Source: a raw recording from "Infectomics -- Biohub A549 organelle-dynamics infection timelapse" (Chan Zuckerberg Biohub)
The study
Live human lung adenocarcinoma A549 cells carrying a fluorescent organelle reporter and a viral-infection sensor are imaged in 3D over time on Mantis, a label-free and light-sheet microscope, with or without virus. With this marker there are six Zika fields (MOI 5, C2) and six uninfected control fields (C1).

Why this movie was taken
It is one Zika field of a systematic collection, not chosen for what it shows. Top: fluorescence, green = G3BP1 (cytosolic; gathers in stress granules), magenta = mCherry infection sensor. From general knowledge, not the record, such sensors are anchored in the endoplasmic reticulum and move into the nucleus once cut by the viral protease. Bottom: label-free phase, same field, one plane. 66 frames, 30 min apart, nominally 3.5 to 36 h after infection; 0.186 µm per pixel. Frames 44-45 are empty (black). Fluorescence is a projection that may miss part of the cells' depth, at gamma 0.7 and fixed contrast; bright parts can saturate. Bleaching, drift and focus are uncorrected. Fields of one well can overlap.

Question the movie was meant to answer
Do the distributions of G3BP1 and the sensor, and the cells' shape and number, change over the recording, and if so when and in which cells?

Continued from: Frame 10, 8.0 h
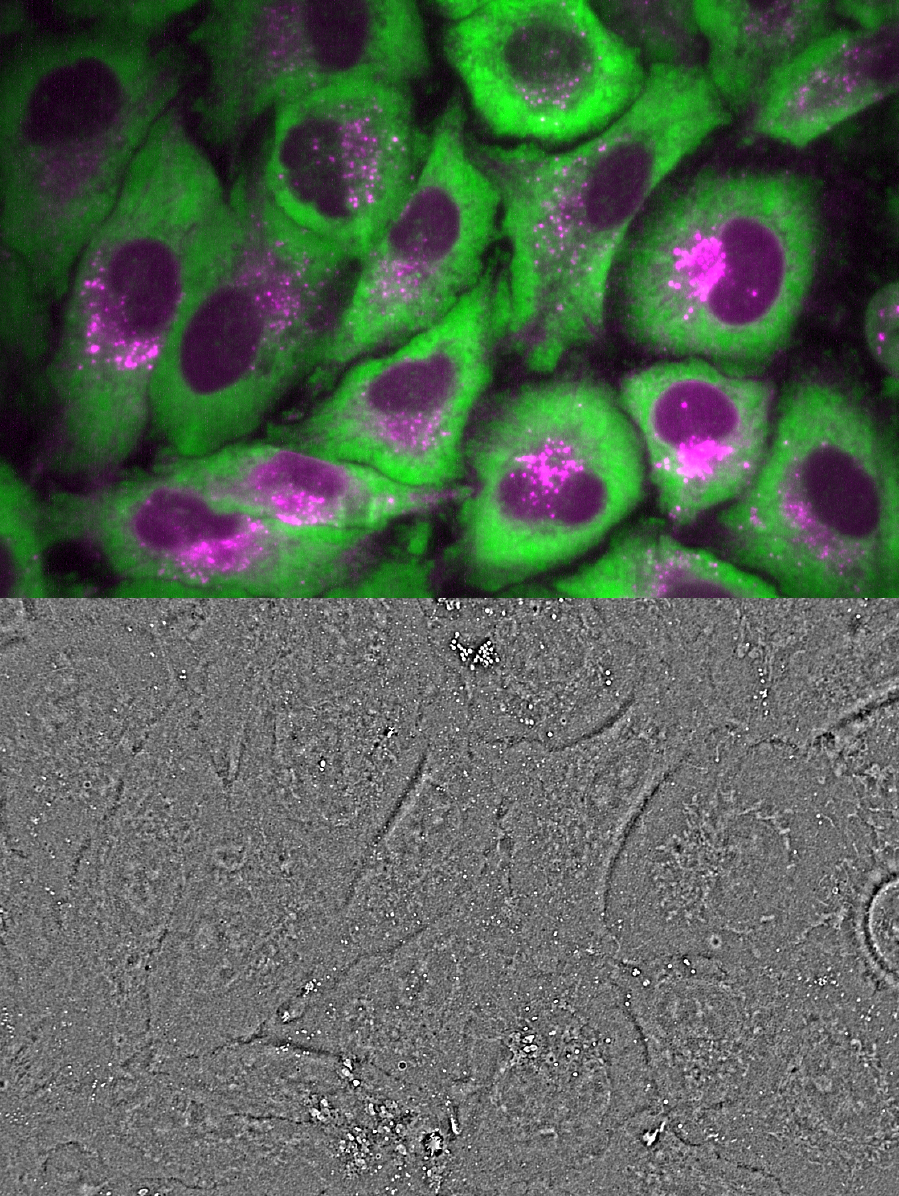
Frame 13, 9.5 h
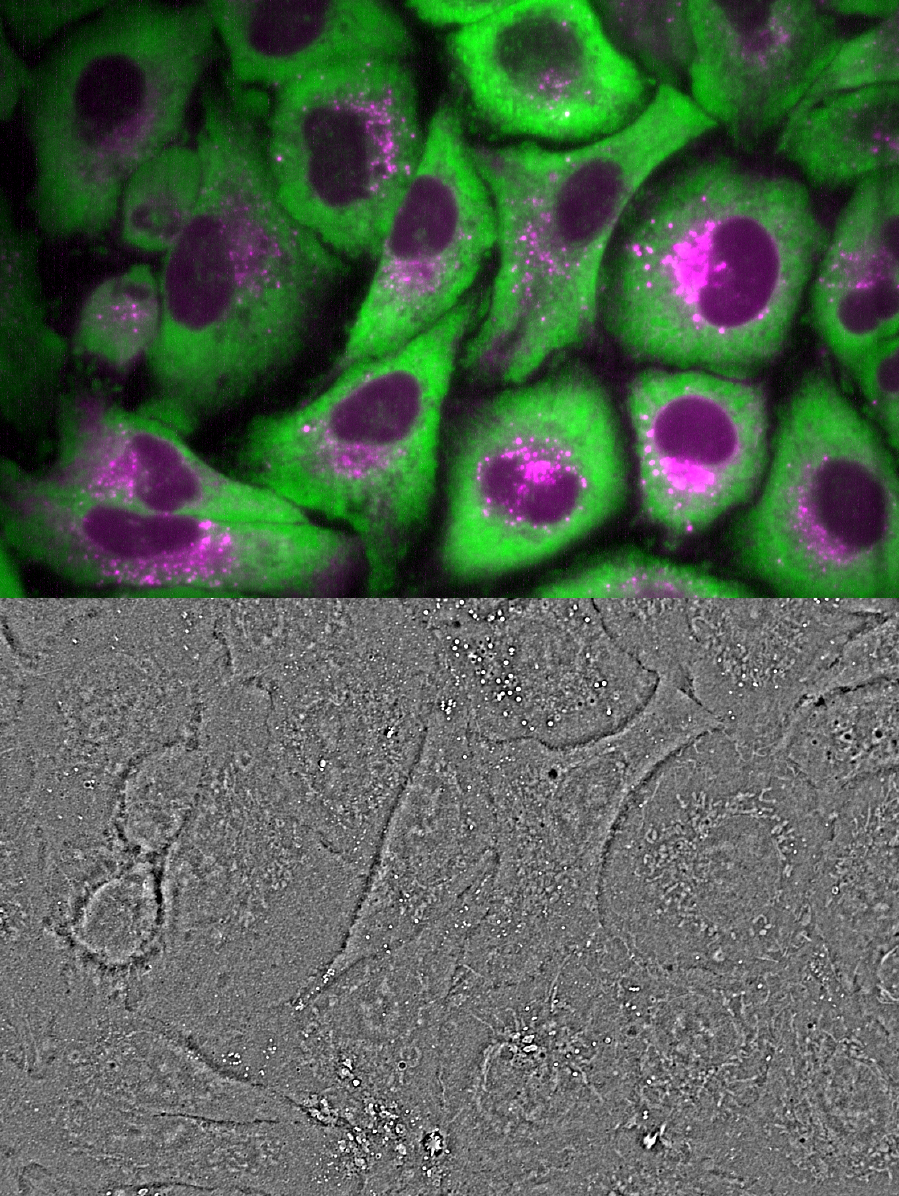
The long cell at the left, with large sensor puncta, has divided, the third division followed through here. Its puncta encircled the nucleus at 8.5 h; by 9.0 h the cell had narrowed, its nucleus was rounder but still G3BP1-free, and the puncta had massed on one side. By 9.5 h two small, smooth daughters hold small, newly formed nuclei facing each other across the division plane, with retraction fibres around them. Open mitosis therefore fitted between frames. Their dimness probably reflects height beyond the imaged depth. Most visible puncta lie in the lower daughter, so inheritance may be unequal.

The rounded cell at the right-hand edge was respreading by 8.5 h, and two nuclei now lie there. It probably divided, which argues against death.

A perinuclear ring before division supports the prophase reading of 4.0 h. A similar ring now surrounds the lower-central cell's intact nucleus, so it may be next.

Repeated division with diffuse G3BP1 and no clear nuclear sensor rise shows no detectable infection response yet.

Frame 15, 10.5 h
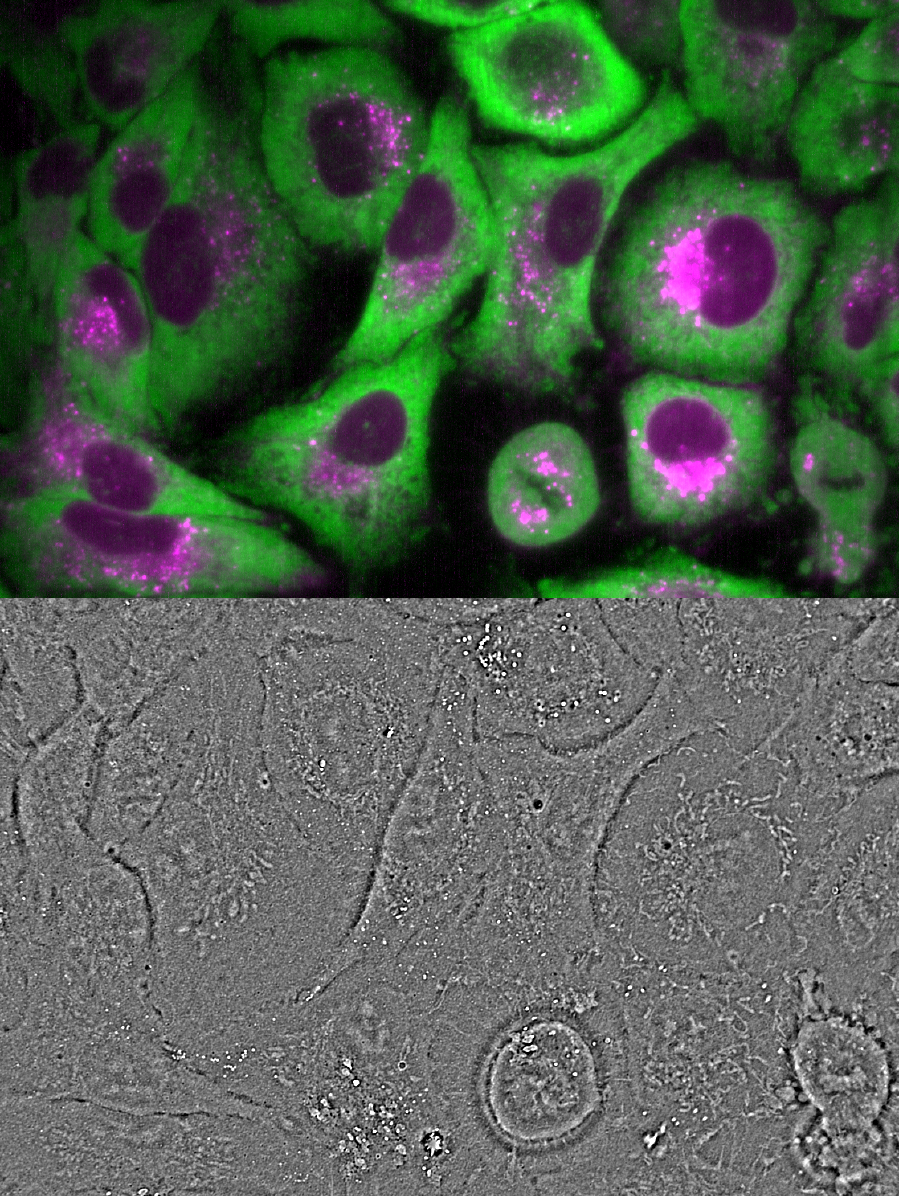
The lower-central cell has entered mitosis, confirming the 9.5 h prediction from its perinuclear ring. At 10.0 h its nucleus was still intact; by 10.5 h it is a smooth ball. A narrow G3BP1-poor bar crosses its middle, probably chromosomes aligned at metaphase, with sensor puncta grouped on both sides, toward the likely spindle poles.

Its lower-right neighbour went further in the same half hour, from a spread cell with an intact nucleus to two lobes joined at a waist. A G3BP1-poor bar in the upper lobe is probably segregated chromosomes, and peripheral blebs fit cytokinesis; without respreading, death is not excluded.

The upper-left cell rounded by 10.0 h, and two flattening cells with separate nuclei now take its place, so it has divided.

The long cell's daughters have respread. Both now show puncta, so their apparent inequality at 9.5 h was at least partly a matter of depth. G3BP1 remains granule-free, and no nucleus shows a clear sensor rise.

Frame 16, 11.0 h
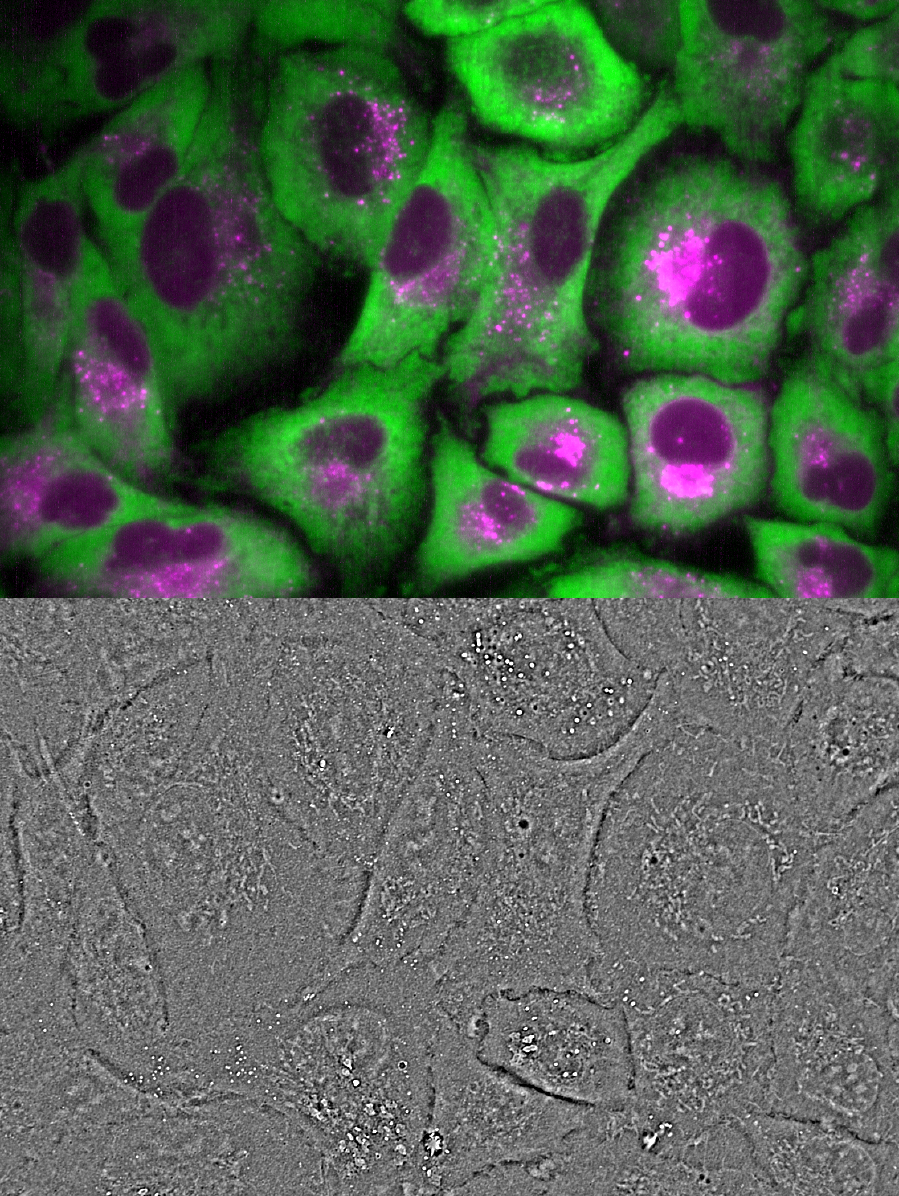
Both cells caught in mitosis at 10.5 h have divided, which settles the metaphase reading and rules out death in the blebbing neighbour. The lower-central cell has become two flattened daughters with separate G3BP1-poor nuclei. The cleft between them runs along the former plate, and most sensor puncta lie on the far side of each nucleus, as expected if vesicles near the spindle poles were passed to both daughters. A few puncta remain beside the cleft, so segregation by pole was not complete.

The two-lobed cell has likewise separated and respread into two smooth-edged cells, each with a G3BP1-free but indented nucleus, probably still remodelling after mitosis. Their return to normal brightness again fits rounded cells having extended beyond the imaged depth.

The square neighbour's puncta have packed more tightly against one side of its intact nucleus, probably through transport toward the centrosome. G3BP1 remains granule-free, and no nucleus shows a clear sensor rise, so cycling continues without a detectable infection response.

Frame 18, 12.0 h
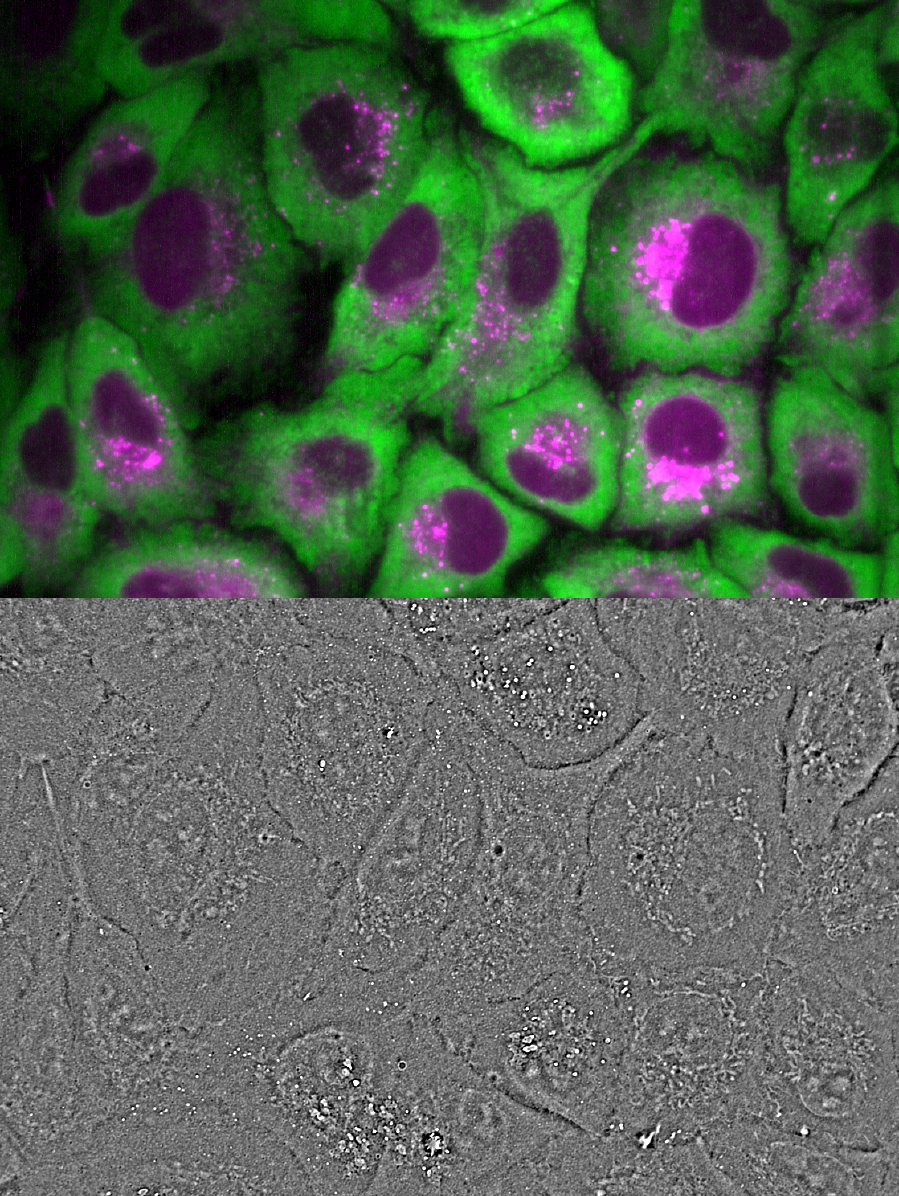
The newest lower-central daughters are rebuilding interphase architecture. The lower daughter's nucleus expands by about a third between 11.5 and 12.0 h, and both nuclei exclude G3BP1 more sharply, as expected when chromatin decondenses and nuclear import resumes. The upper daughter's nucleus was notched at 11.5 h and is now a smoother bean shape, consistent with envelope remodelling. Puncta still lie mainly on the sides away from the sister, but more loosely, and the cells now press along a narrower cleft.

In the square neighbour, the tight cluster has opened into separate round bodies beside an intact nucleus. This reverses the packing noted at 11.0 h, so that was probably reversible vesicle transport, with focus perhaps contributing, rather than a step toward division.

The cell near the upper right edge has retracted into a sharply bounded oval with puncta across its nuclear region. It may be preparing for mitosis, but its nucleus remains G3BP1-poor, and local retraction is possible. G3BP1 forms no granules, and nuclear sensor shows no clear rise.

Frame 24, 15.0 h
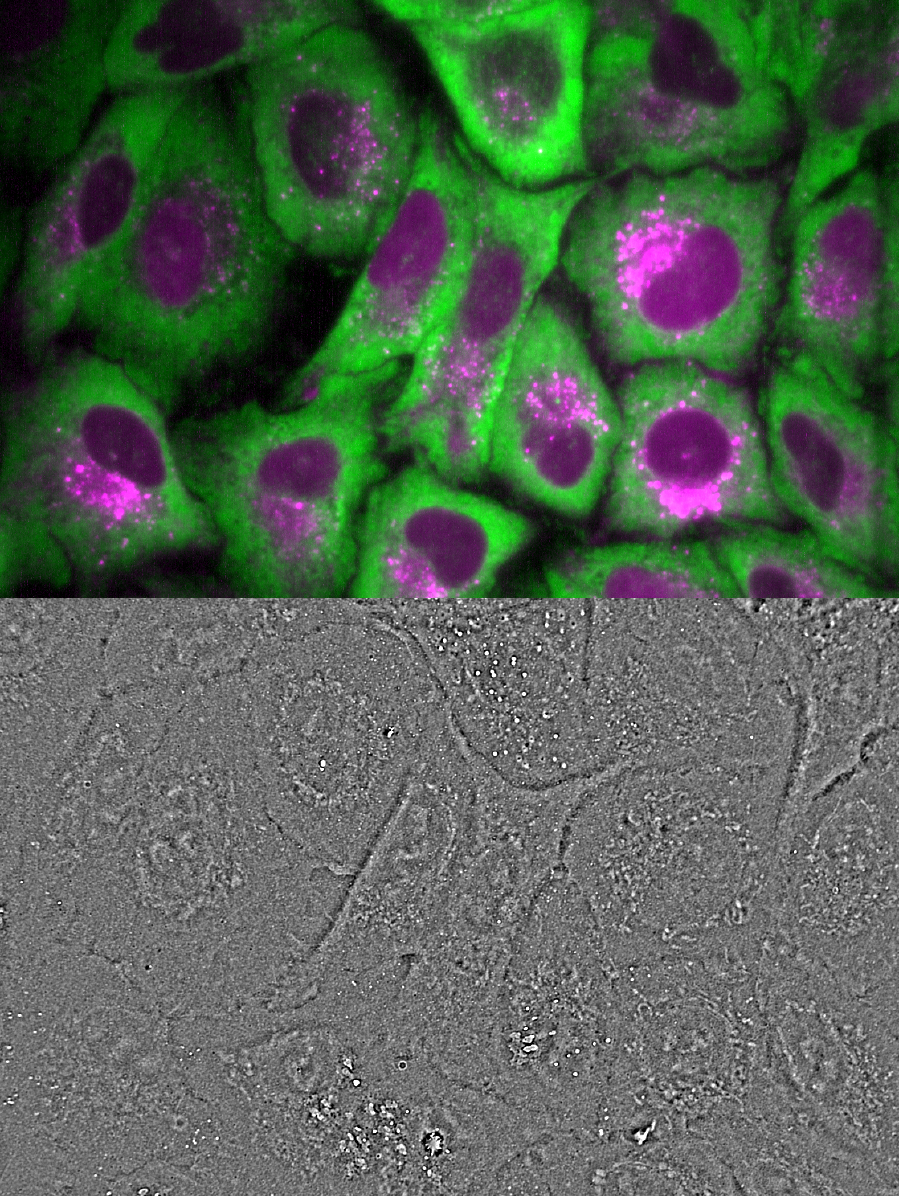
Some cells now show what may be the first sign of viral protease activity. From about 12.5 to 13.5 h nuclear sensor climbs in the large cell whose puncta cluster on one side of its nucleus (the large square cell), the two elongated central cells and the broad cell at the left, reaching about 1.7 to 2 times its 8 to 11 h level by 15.0 h; a cell near the right edge brightens too. Nuclei in the upper-left and lower-left cells stay dark and uninfected cells of the same experiment stay at baseline, so a field-wide brightness change is unlikely. The timing suits a protease accumulating as polyprotein is translated; a similar ER-anchored sensor began entering nuclei about 8 h after dengue infection (PMC9640912). The rise is still modest, so it must persist and strengthen to count as cleavage.

G3BP1 remains diffuse without granules, so any early infection has not triggered detectable stress granules.

No division is evident in this interval. The upper-right oval cell stretched out instead of dividing, which favours local retraction over mitotic preparation. The newest lower-central daughters have pulled apart, the upper one extending a tip between neighbours. Both nuclei are indented again beside their puncta, so the smoothing noted at 12.0 h was not lasting and probably reflects changing cytoskeletal forces.

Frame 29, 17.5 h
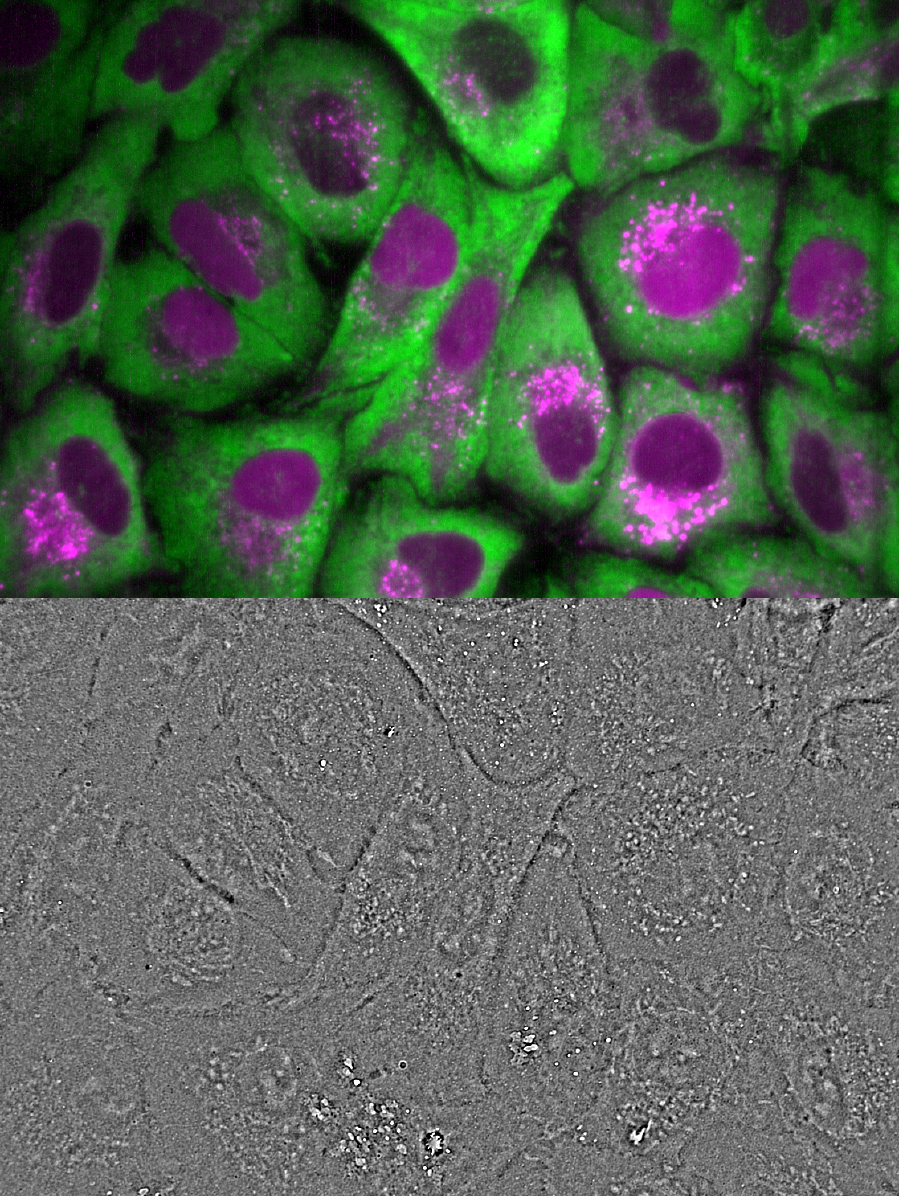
Viral protease activity now looks likelier in a subset of cells: the nuclear sensor rise seen at 15.0 h has persisted and strengthened in both elongated central cells, the large square cell, the cell near the right edge and the cell left of lower centre. The upper-left cell with scattered puncta and the lower-left cell keep darker nuclei, so uneven infection timing or sensor level is more plausible than a global brightness change.

The broad left cell, one of the early risers, has divided. Its nuclear sensor dropped abruptly by 16.0 h, probably as envelope breakdown released soluble mCherry; by 16.5 h the cell had retracted around a dark central bar, probably metaphase chromosomes. Two daughters were separating at 17.0 h, and by 17.5 h both nuclei had refilled with sensor. Such rapid refilling points to re-import of an existing soluble pool rather than new cleavage, and suggests that any early infection did not block division.

G3BP1 remains diffuse, without stress granules.

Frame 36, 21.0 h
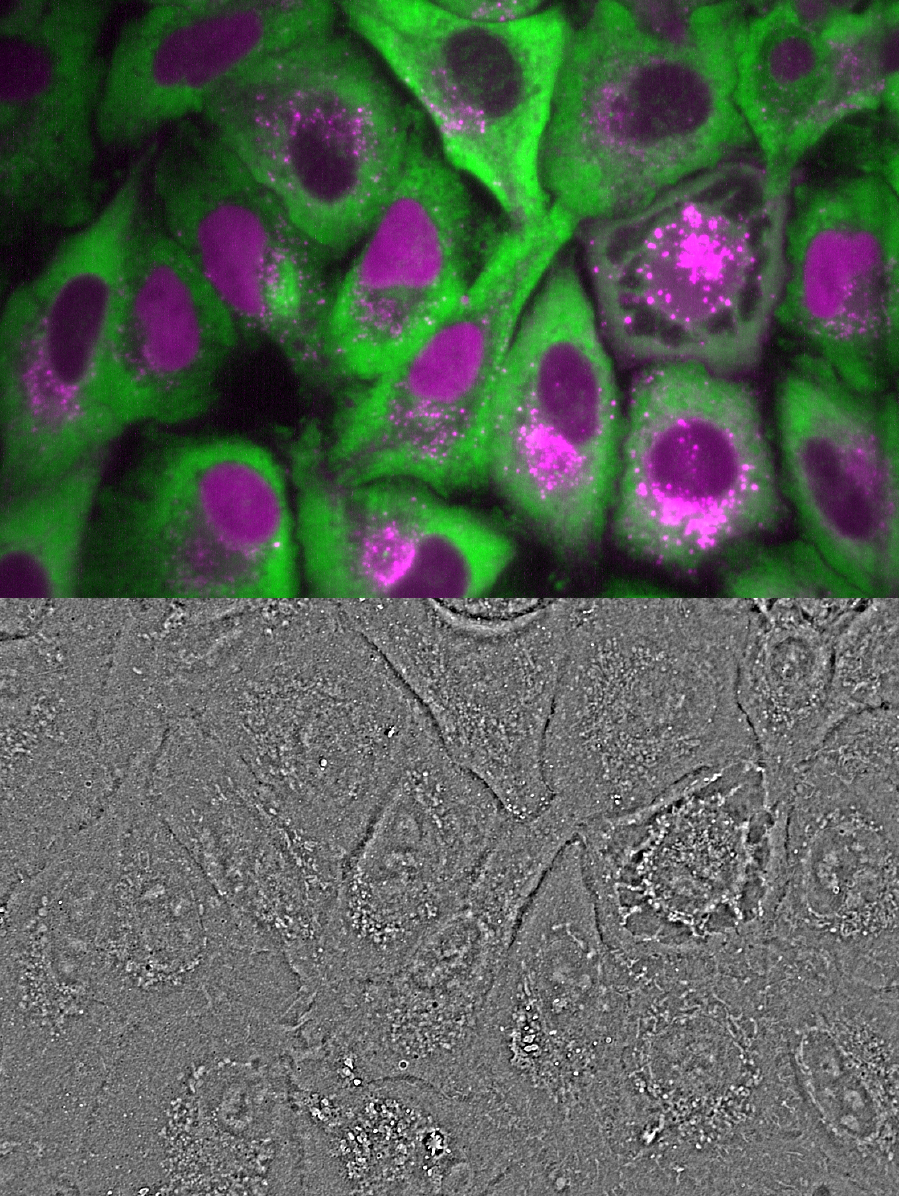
The large square cell, one of those with rising nuclear sensor, is now injured, the first clear cell injury here. Small G3BP1-free spaces ring its edge at 20.0 h and become large vacuoles by 20.5 h, with matching cavities in phase. Between 19.5 and 21.0 h its cytosolic G3BP1 falls by about a third while the nuclear region gains some, and nuclear sensor halves by 20.5 h. Sensor puncta stay bright and crowd over the nucleus, so soluble protein is probably diluted by swelling or mixing across a weakened nuclear envelope; a change in cell height or some loss from the cell remains possible. In other work, Zika causes paraptosis-like death with vacuoles derived from the ER (PMC6971992), but this movie cannot identify their membrane or prove that virus caused them.

The other likely infected cells stay intact with strong nuclear sensor, and the upper-left cell with the formerly lobed nucleus has joined them. The upper elongated cell's nucleus flattens against a G3BP1-poor zone, possibly a viral replication region. From about 19.0 h, one daughter of the broad left cell holds a diffuse G3BP1 patch beside its nucleus, unlike scattered stress granules.

